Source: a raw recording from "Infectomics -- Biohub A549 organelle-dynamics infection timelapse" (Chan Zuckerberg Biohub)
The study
Live A549 human lung adenocarcinoma cells carrying fluorescent reporters are imaged over time on Mantis, a combined label-free and light-sheet microscope. With this marker, 81 fields were filmed in each of three conditions: uninfected, dengue virus (MOI 5) and Zika virus (MOI 5).

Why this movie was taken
It is one field of the Zika well (B4, MOI 5), part of a systematic collection for comparing conditions; it was not chosen for what it shows and may be uneventful. Left panel: fluorescence, green = CAAX-mScarlet (plasma membrane), magenta = H2B-IFP (nucleus). Right panel: label-free phase of the same field, a single plane. No channel reports which cells are infected. 11 frames, 120 min apart, from 5 h to 25 h after infection (taking the archive's 'hours post perturbation' as the first frame); 0.260 µm per pixel at full size. Fluorescence is a projection that may not span the cells' whole depth, shown with gamma 0.7 and fixed contrast; the brightest parts can saturate. Bleaching, drift and focus are uncorrected. Fields of one well can overlap, so they are not independent replicates.

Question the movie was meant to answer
Do the shape, membrane, nuclei, number or label-free appearance of the cells change over this period after Zika virus addition, and if so, how and when?

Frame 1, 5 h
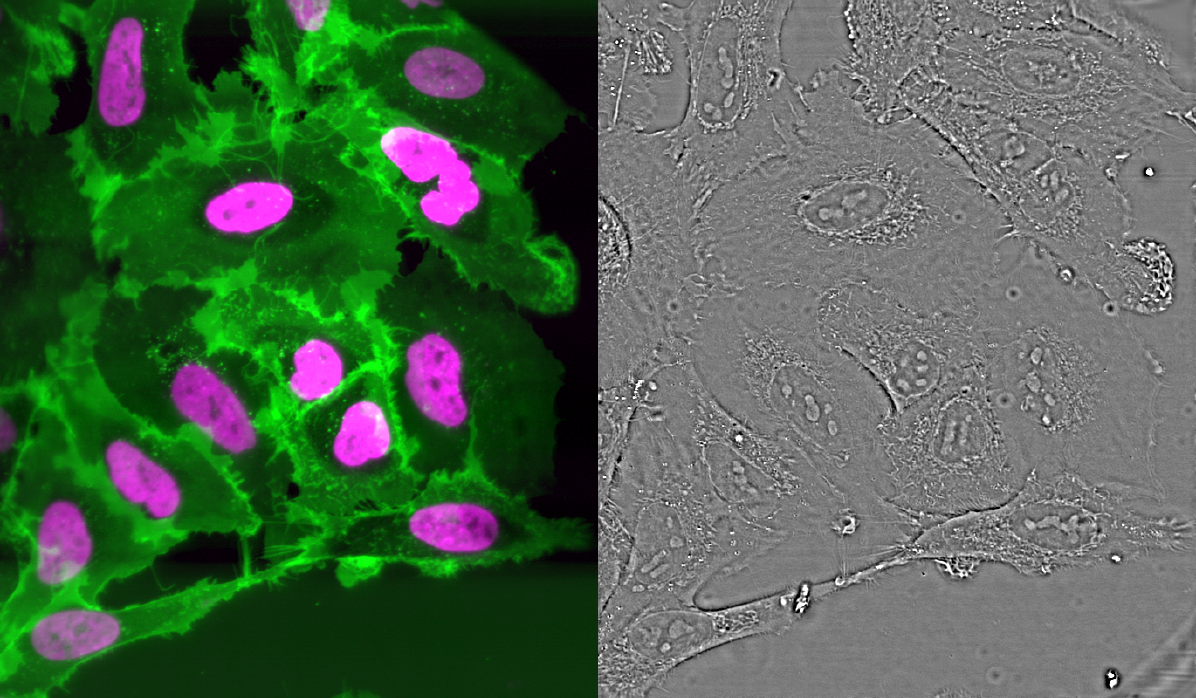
These are A549 lung epithelial cells in a loose, incomplete sheet, still spread and intact 5 h into Zika exposure. CAAX-mScarlet is anchored by its lipid tail to the inner face of the plasma membrane, so it shines most where membrane folds or neighbours overlap: along spiky cell borders, in fine protrusions or retraction fibres, and in the ruffled lobe at the upper-right free edge. Scattered puncta inside the cells are probably endosomal or Golgi membrane. H2B-IFP marks chromatin. The smooth, mostly oval nuclei are in interphase, with dark gaps matching the dense nucleoli seen in phase. In the upper right, two bright nuclei lie against each other, perhaps in one binucleate cell. Phase also shows granular organelles, probably mitochondria, vesicles and lipid droplets, gathered around nuclei, while the outer lamellae are thin and smooth.

In other work, Zika enters by endocytosis and replicates on remodelled endoplasmic reticulum, and some infected cells later develop large vacuoles, round up or die. By 5 h entry and early translation could be under way, but nothing here shows which cells are infected. I see no clear mitosis, nuclear fragmentation or widespread vacuolation. This is the baseline against which later change in shape, membrane, nuclei or number can be judged.

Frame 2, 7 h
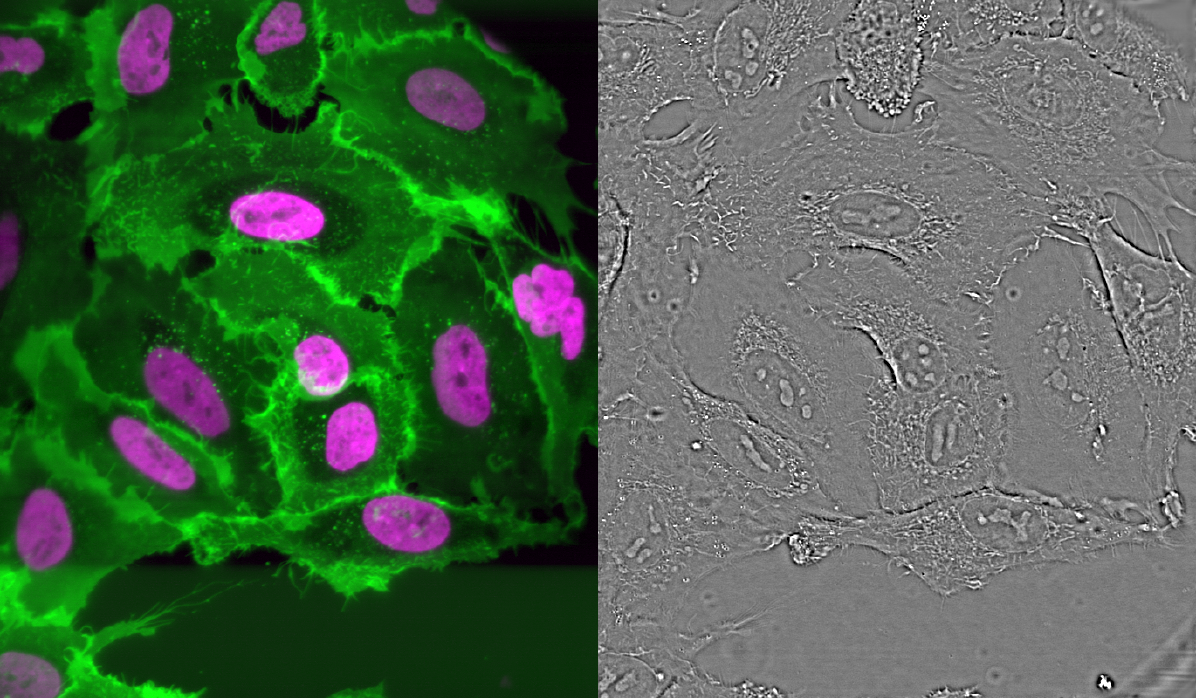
The sheet is rearranging mainly by cell migration. The cell with the bright, irregular nucleus has crawled down the right free edge and its nucleus has moved well past its former neighbour, leaving taut CAAX-positive strands behind it, probably retraction fibres still stuck to the substrate. The ruffled lobe seen at 5 h was therefore probably its leading edge. Its chromatin now looks like a cluster of lobes, so a multilobed nucleus is as likely as my earlier binucleate reading; its outline is probably a pre-existing abnormality.

At the lower edge, the long process linking two cells has gone: one has drawn its end in, while the other has moved away, leaving thin fibres. At the top, a compact, granule-rich cell has come further into view, with gaps opening around it, as if pulling away from neighbours or moving in.

Nuclei shift in different directions, which argues against stage drift alone. I see no mitosis or death, and this motility is ordinary for A549, so nothing points to Zika.

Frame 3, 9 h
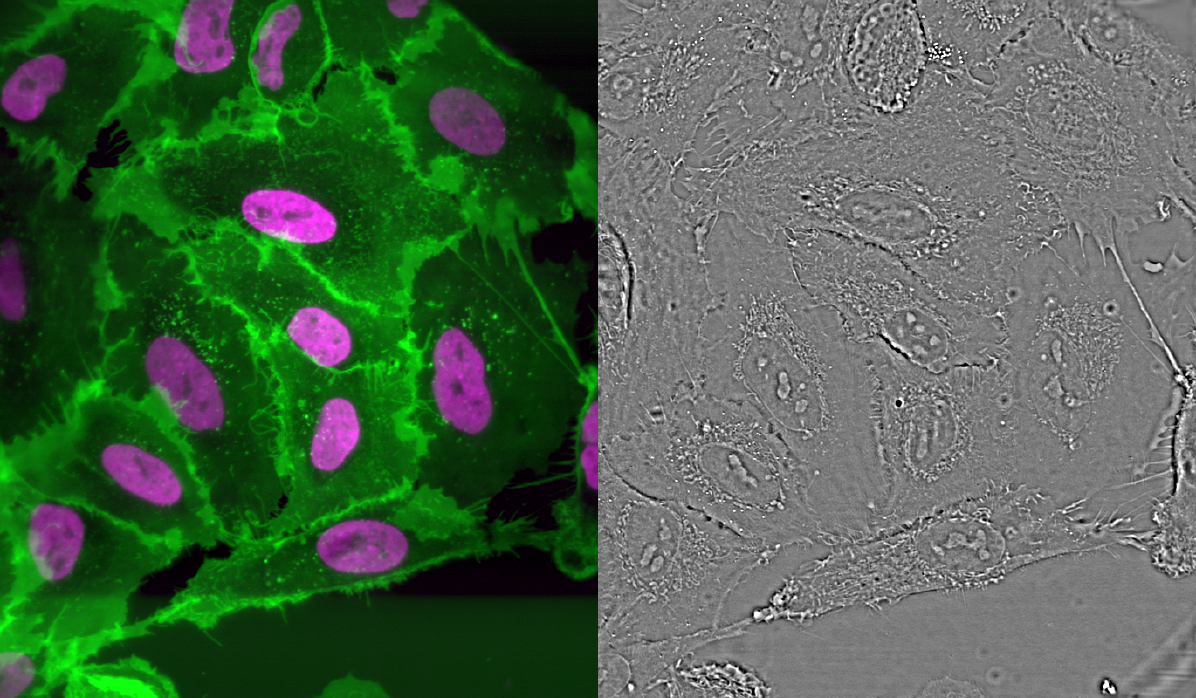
The cells are still migrating and re-spreading, opening some gaps in the sheet and closing others. The cell with the multilobed nucleus has crawled farther down the right edge, drawing out a long CAAX-positive tail still anchored to the upper cell. The pull is probably taken up by old adhesions that have not yet released, and fine fibres now bridge the widening gap to its large, flat neighbour.

In the centre, the two cells whose nuclei nearly touched have shifted apart, their nuclear centres separating from about 20 to 26 µm. The membrane border between them, already visible at 5 h, no longer overlaps the upper nucleus and runs as a thin line across the gap. That nucleus has lost most of its bright membrane rim and become more oval, as if its cell has flattened. The cell on the lower edge has moved back toward its left neighbour and joined it again by a long process. The holes around the compact cell at the top have largely closed, though its nucleus is now narrow and bent.

Puncta are more conspicuous beside two nuclei, perhaps from endosome or Golgi clustering, but a focus change could do the same. I see no mitosis, death or widespread vacuolation, so nothing here is specific to Zika.

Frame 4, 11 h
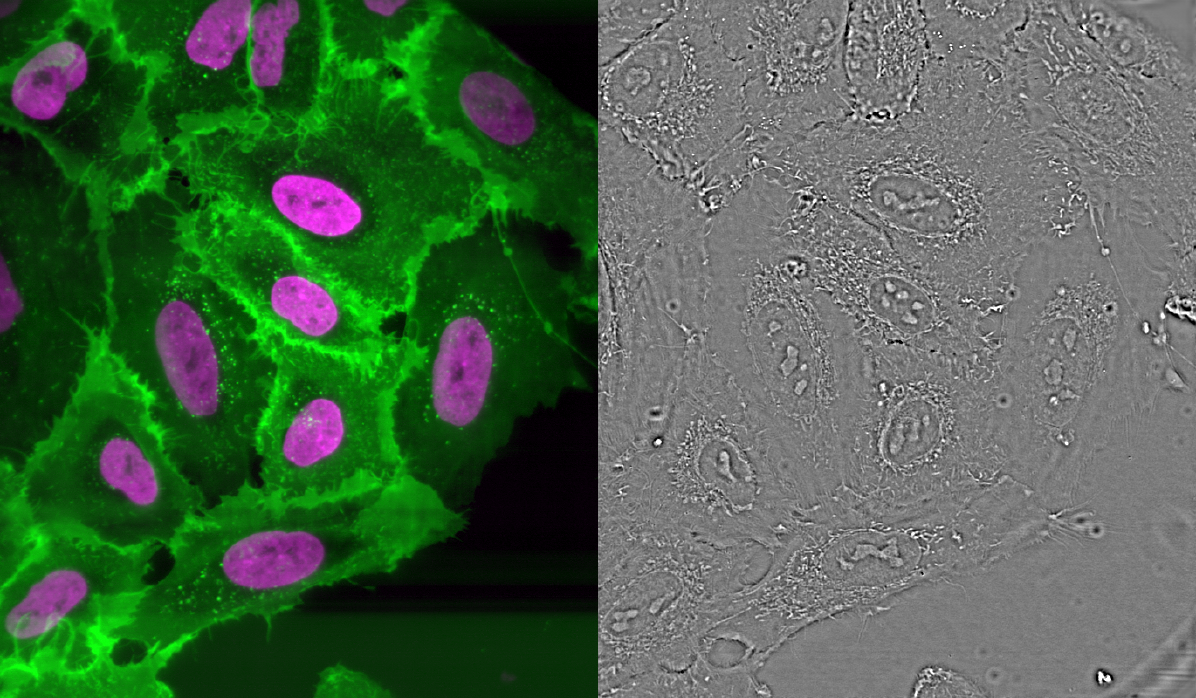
The cell with the multilobed nucleus has crawled out of view past the right edge, and the sheet behind it is relaxing and re-spreading. Its thick, taut tail has become a thin CAAX-positive thread with beads along it, lying over the large flat neighbour. Beading is typical of a retraction fibre that has lost its cytoskeletal core, so most of the tail was probably reeled in or broken. The bridging fibres have gone too, leaving that neighbour with a free, thin lamella.

The lower-edge cell, also freed of its right-hand contacts, has pulled in that end, fanned out a broad lamella and shifted toward its left neighbour, closing most of the gap between them. In the centre, the two nuclei have moved farther apart, the border between them is thicker, probably from overlapping or folded membrane, and a small hole has opened at its end.

Perinuclear puncta persist, making a brief focus change less likely as their cause. I see no mitosis, death or widespread vacuolation; the nucleus that left is migration, not cell loss.

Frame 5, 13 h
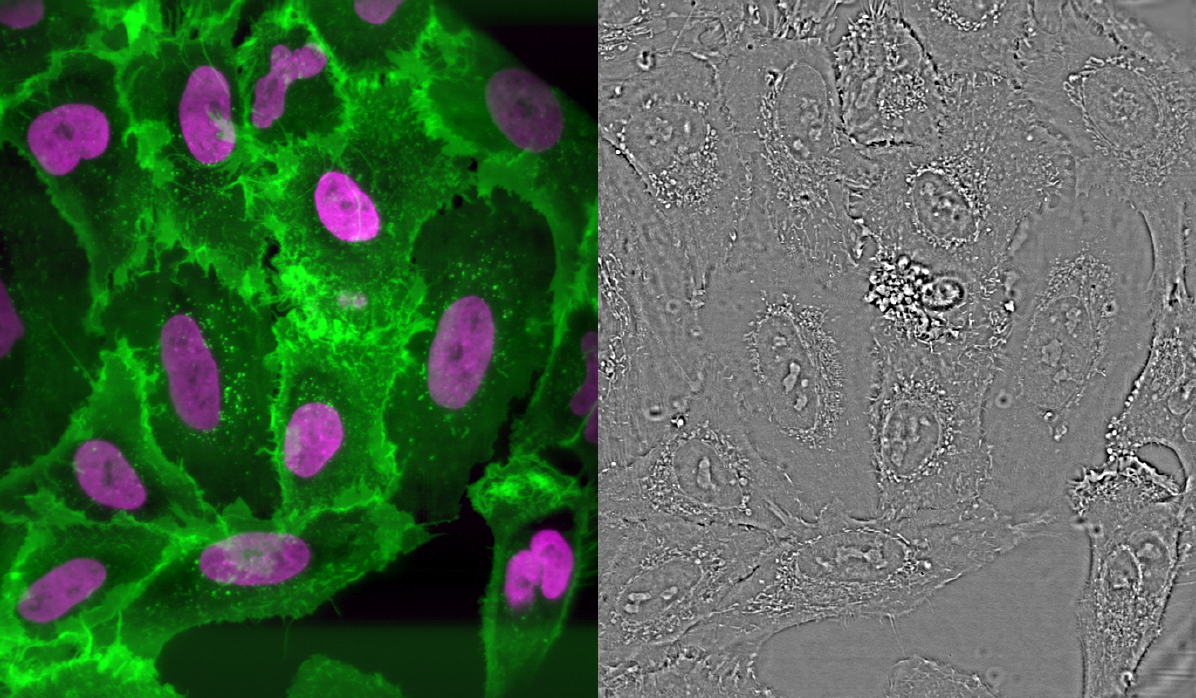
One cell in the centre has abruptly collapsed, probably by dying. Its oval, interphase nucleus has been replaced by a small, faint H2B remnant. Phase shows a compact cluster of refractile granules and a round body there, while CAAX-positive membrane is crumpled into folds and tangled fibres. This suggests blebbing and fragmentation, with neighbours probably spreading into its space. Mitotic rounding is less likely because no bright condensed chromosomes are visible, but a rounded cell could lie partly above the projected depth, so the next frame matters. A single event does not show that Zika caused it.

A cell with a bright, lobed nucleus has entered at lower right, probably the one that left earlier; it has a dense crown of membrane ruffles facing the sheet. Phase now favours two apposed nuclei, reviving my binucleate reading. Another cell has moved in beside the large flat neighbour, narrowing its free margin. The compact cell's nucleus at the top is now strongly constricted, but unfragmented. Elsewhere nuclei look intact, without widespread vacuolation.

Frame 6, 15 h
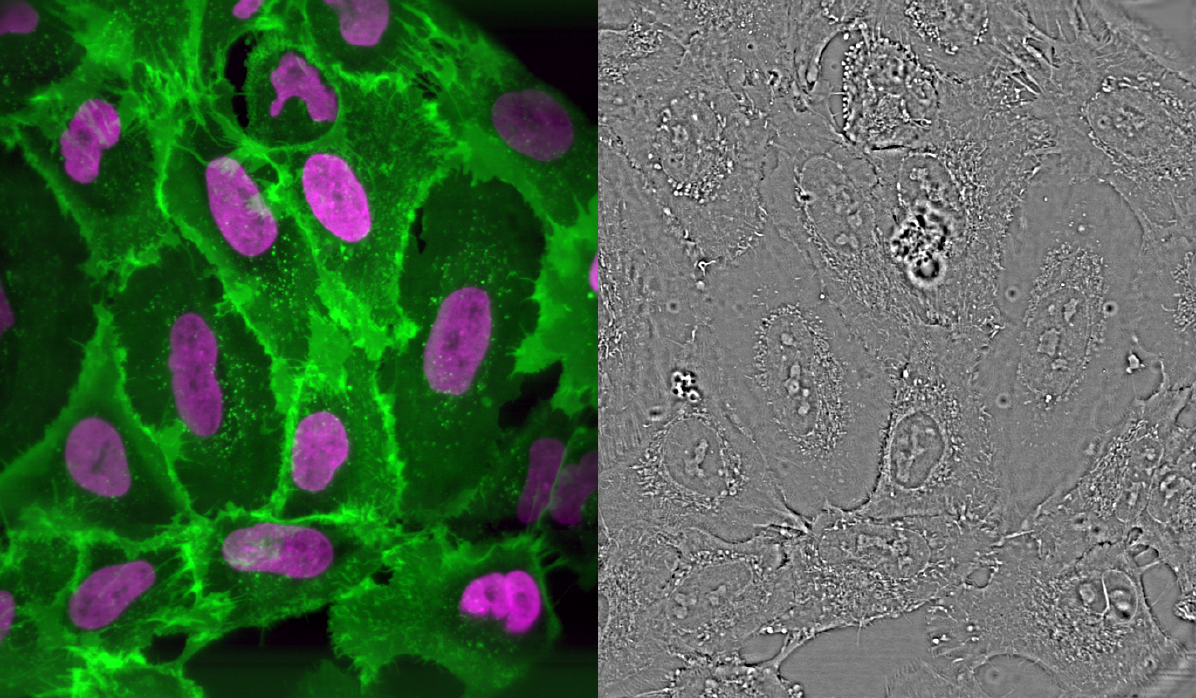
The sheet is closing over the place where the central cell collapsed. Its H2B remnant is no longer visible, and no rounded cell or daughter nuclei have appeared there, so death is now much better supported than mitosis. Phase still shows a compact refractile cluster, now beside the upper central nucleus, probably debris carried on or engulfed by a neighbour. The tangled CAAX-positive folds have given way to smooth, overlapping lamellae. A neighbouring nucleus has moved down from the top toward the site, leaving a hole and taut strands behind it, which fits migration into freed space.

The compact cell beside that hole is now more rounded, with its chromatin bent into an irregular C shape. It may be stressed or squeezed, but the nucleus has not fragmented.

At lower right, the cell with lobed or paired nuclei has exchanged its ruffled crown for a broad lamella that meets the lower-edge cell, while two nuclei have entered beside the flat neighbour. I see no mitosis or widespread vacuolation, and one probable death does not establish a Zika effect.

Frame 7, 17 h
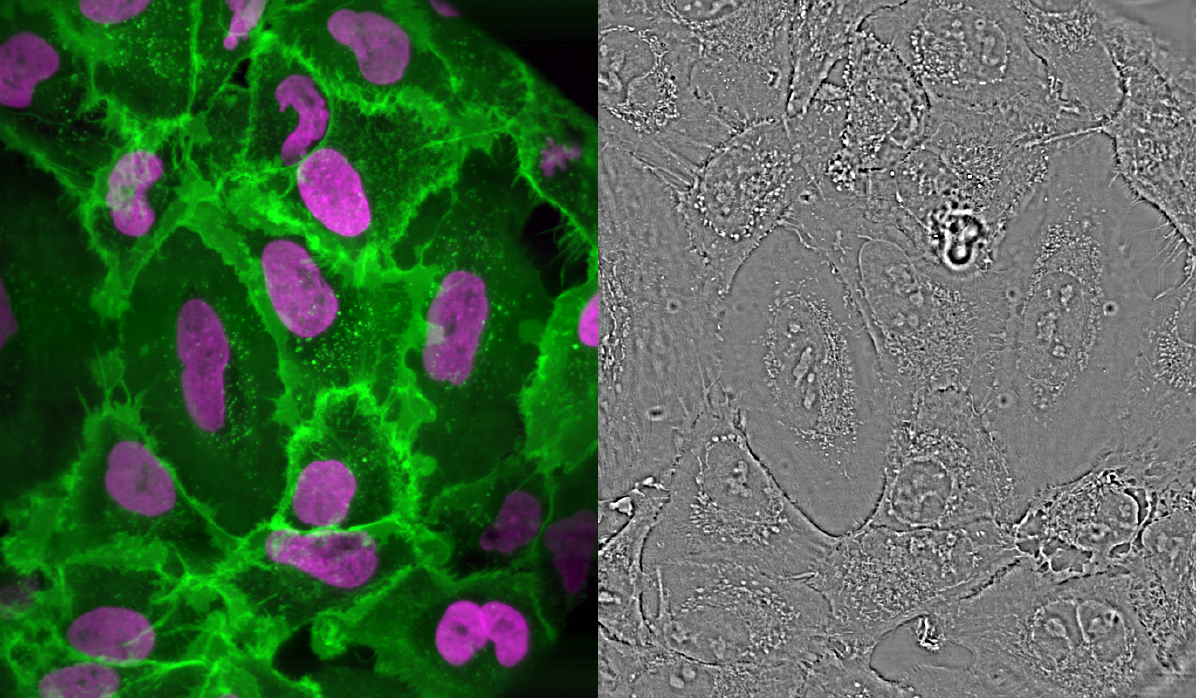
The sheet is consolidating, and one of its cells is dividing. At the upper right edge, the large oval nucleus of 15 h has condensed into a small, bright H2B cluster with projecting chromosome arms and no nuclear outline, inside a cell that phase shows as plump and granule-filled. That is mitosis, probably prometaphase or metaphase.

Cells are still converging on the site of the earlier death, and most gaps around it have closed. The nucleus that started that move at 15 h has advanced to below the debris, while the refractile cluster has compacted into a small, rounded body without detectable H2B. That fits a neighbour condensing an engulfed corpse, though it could simply be resting on top.

The compact cell at the top has re-spread and its hole has sealed, yet its nucleus stays hooked around its own granular cytoplasm. Its upper neighbour has come into view with a bean-shaped nucleus, also facing a granular mass. Crowding could bend both, but in other work Zika gathers endoplasmic reticulum into a compartment that hollows the nucleus beside it [PMC8699624], so a viral effect is possible.

Below the centre, one cell has broadened a ruffled front upward, and the nucleus beneath it is dented at their border. The bright lobed chromatin now resolves into two apposed nuclei, strongly favouring a binucleate cell. The dim-nucleus cell at lower right has contracted and looks coarse in phase; widespread vacuolation is absent.

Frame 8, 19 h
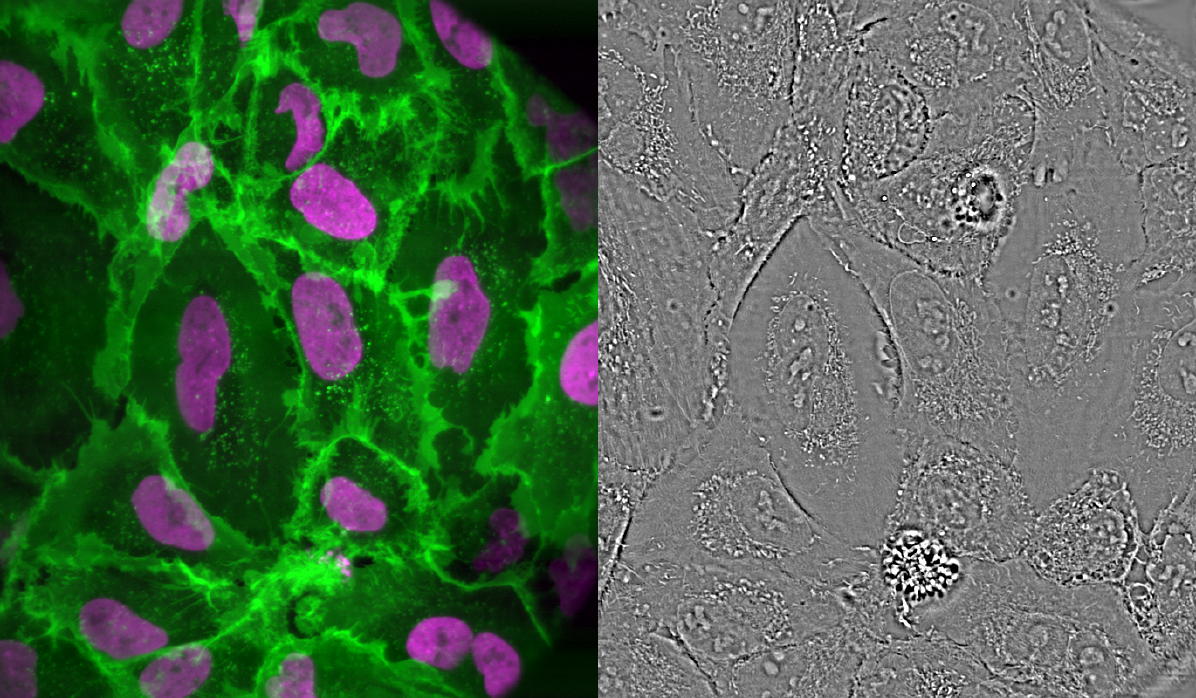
A second cell has died, this time with recognisable apoptotic features. At 17 h its nucleus was dented against its neighbour below the centre but still whole. Now its H2B survives only as a cluster of small bright fragments, phase shows a ball of refractile blebs, and CAAX-positive membrane forms a dense tangle around it. This fits caspase-driven chromatin fragmentation and blebbing, completed within two hours. The scattered clumps do not look like mitosis. Neighbouring membranes already press against the remains, and the adjoining nucleus is smaller in outline and tilted.

The earlier corpse, still beside the upper central nucleus, has lost contrast and loosened into a granular ring, probably because that cell is digesting it.

At the upper right edge, the mitosis of 17 h has finished. Two dim nuclei, lobed as newly reformed nuclei often are, lie either side of a straight new CAAX-positive border, so cytokinesis followed within two hours. At least one cell in this well can therefore still divide normally. The paired nuclei of the lower-right cell have separated without a clear membrane between them, supporting binucleation. The coarse cell nearby remains contracted, and its nucleus is smaller and irregular with clumped chromatin, so it may be stressed. Two deaths could reflect Zika or background loss; widespread vacuolation is still absent.

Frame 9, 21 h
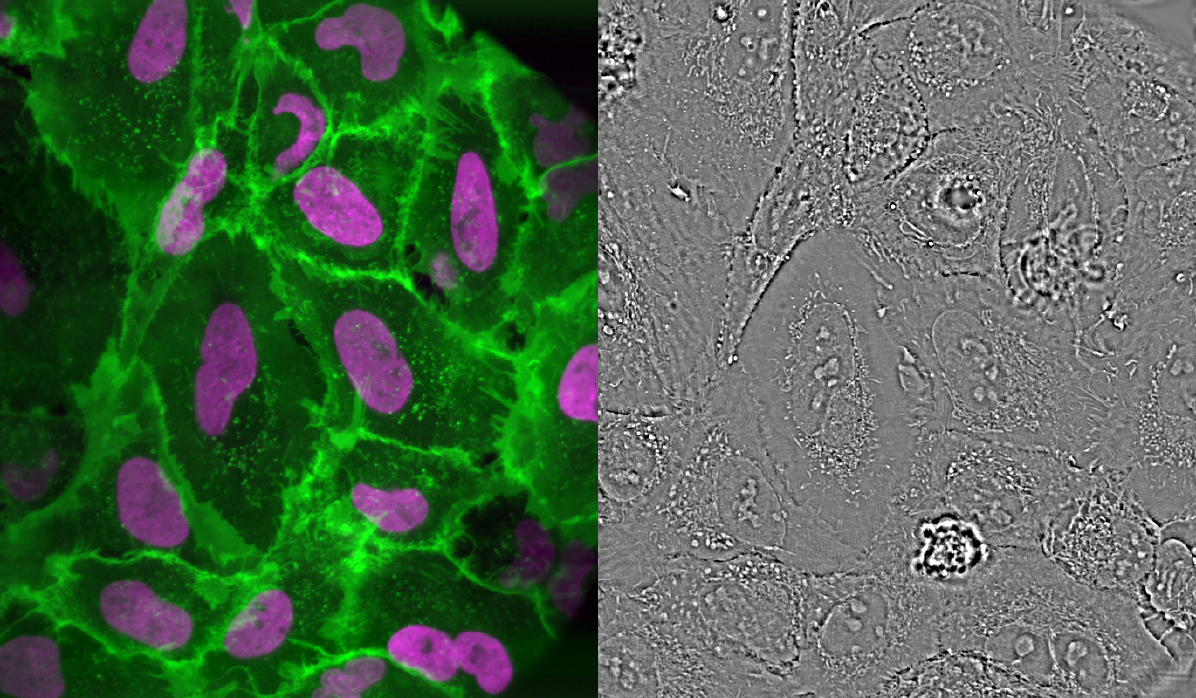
A third cell has probably died, this time the large, flat one right of centre. Its oval nucleus is gone, leaving a small, dim H2B remnant beside small membrane gaps, and phase shows a fresh, loose tangle of refractile blebs there. The central cell and the ruffled right-hand neighbour have spread across its territory and now meet along a spiky CAAX-positive border. The elongated nucleus just above the remnant probably migrated down from the top edge, where a nucleus is now missing; the identities could be swapped, but one cell would still be lost.

The second corpse has shrunk to a tight ball without detectable H2B fragments. The adjoining nucleus is now indented on the side away from the corpse, where granules gather in phase, so pressure from the corpse does not explain it. The first corpse is smaller again, consistent with continued digestion. At the upper left edge, a nucleus has disappeared and a refractile cluster has appeared, so a fourth death is possible.

Deaths have been confined to 13 h onward so far, with a six-hour pause after the first, which fits Zika cytopathy but also background loss. The two daughter nuclei at the upper right edge persist either side of their shared border. I see no widespread vacuolation or new mitosis.

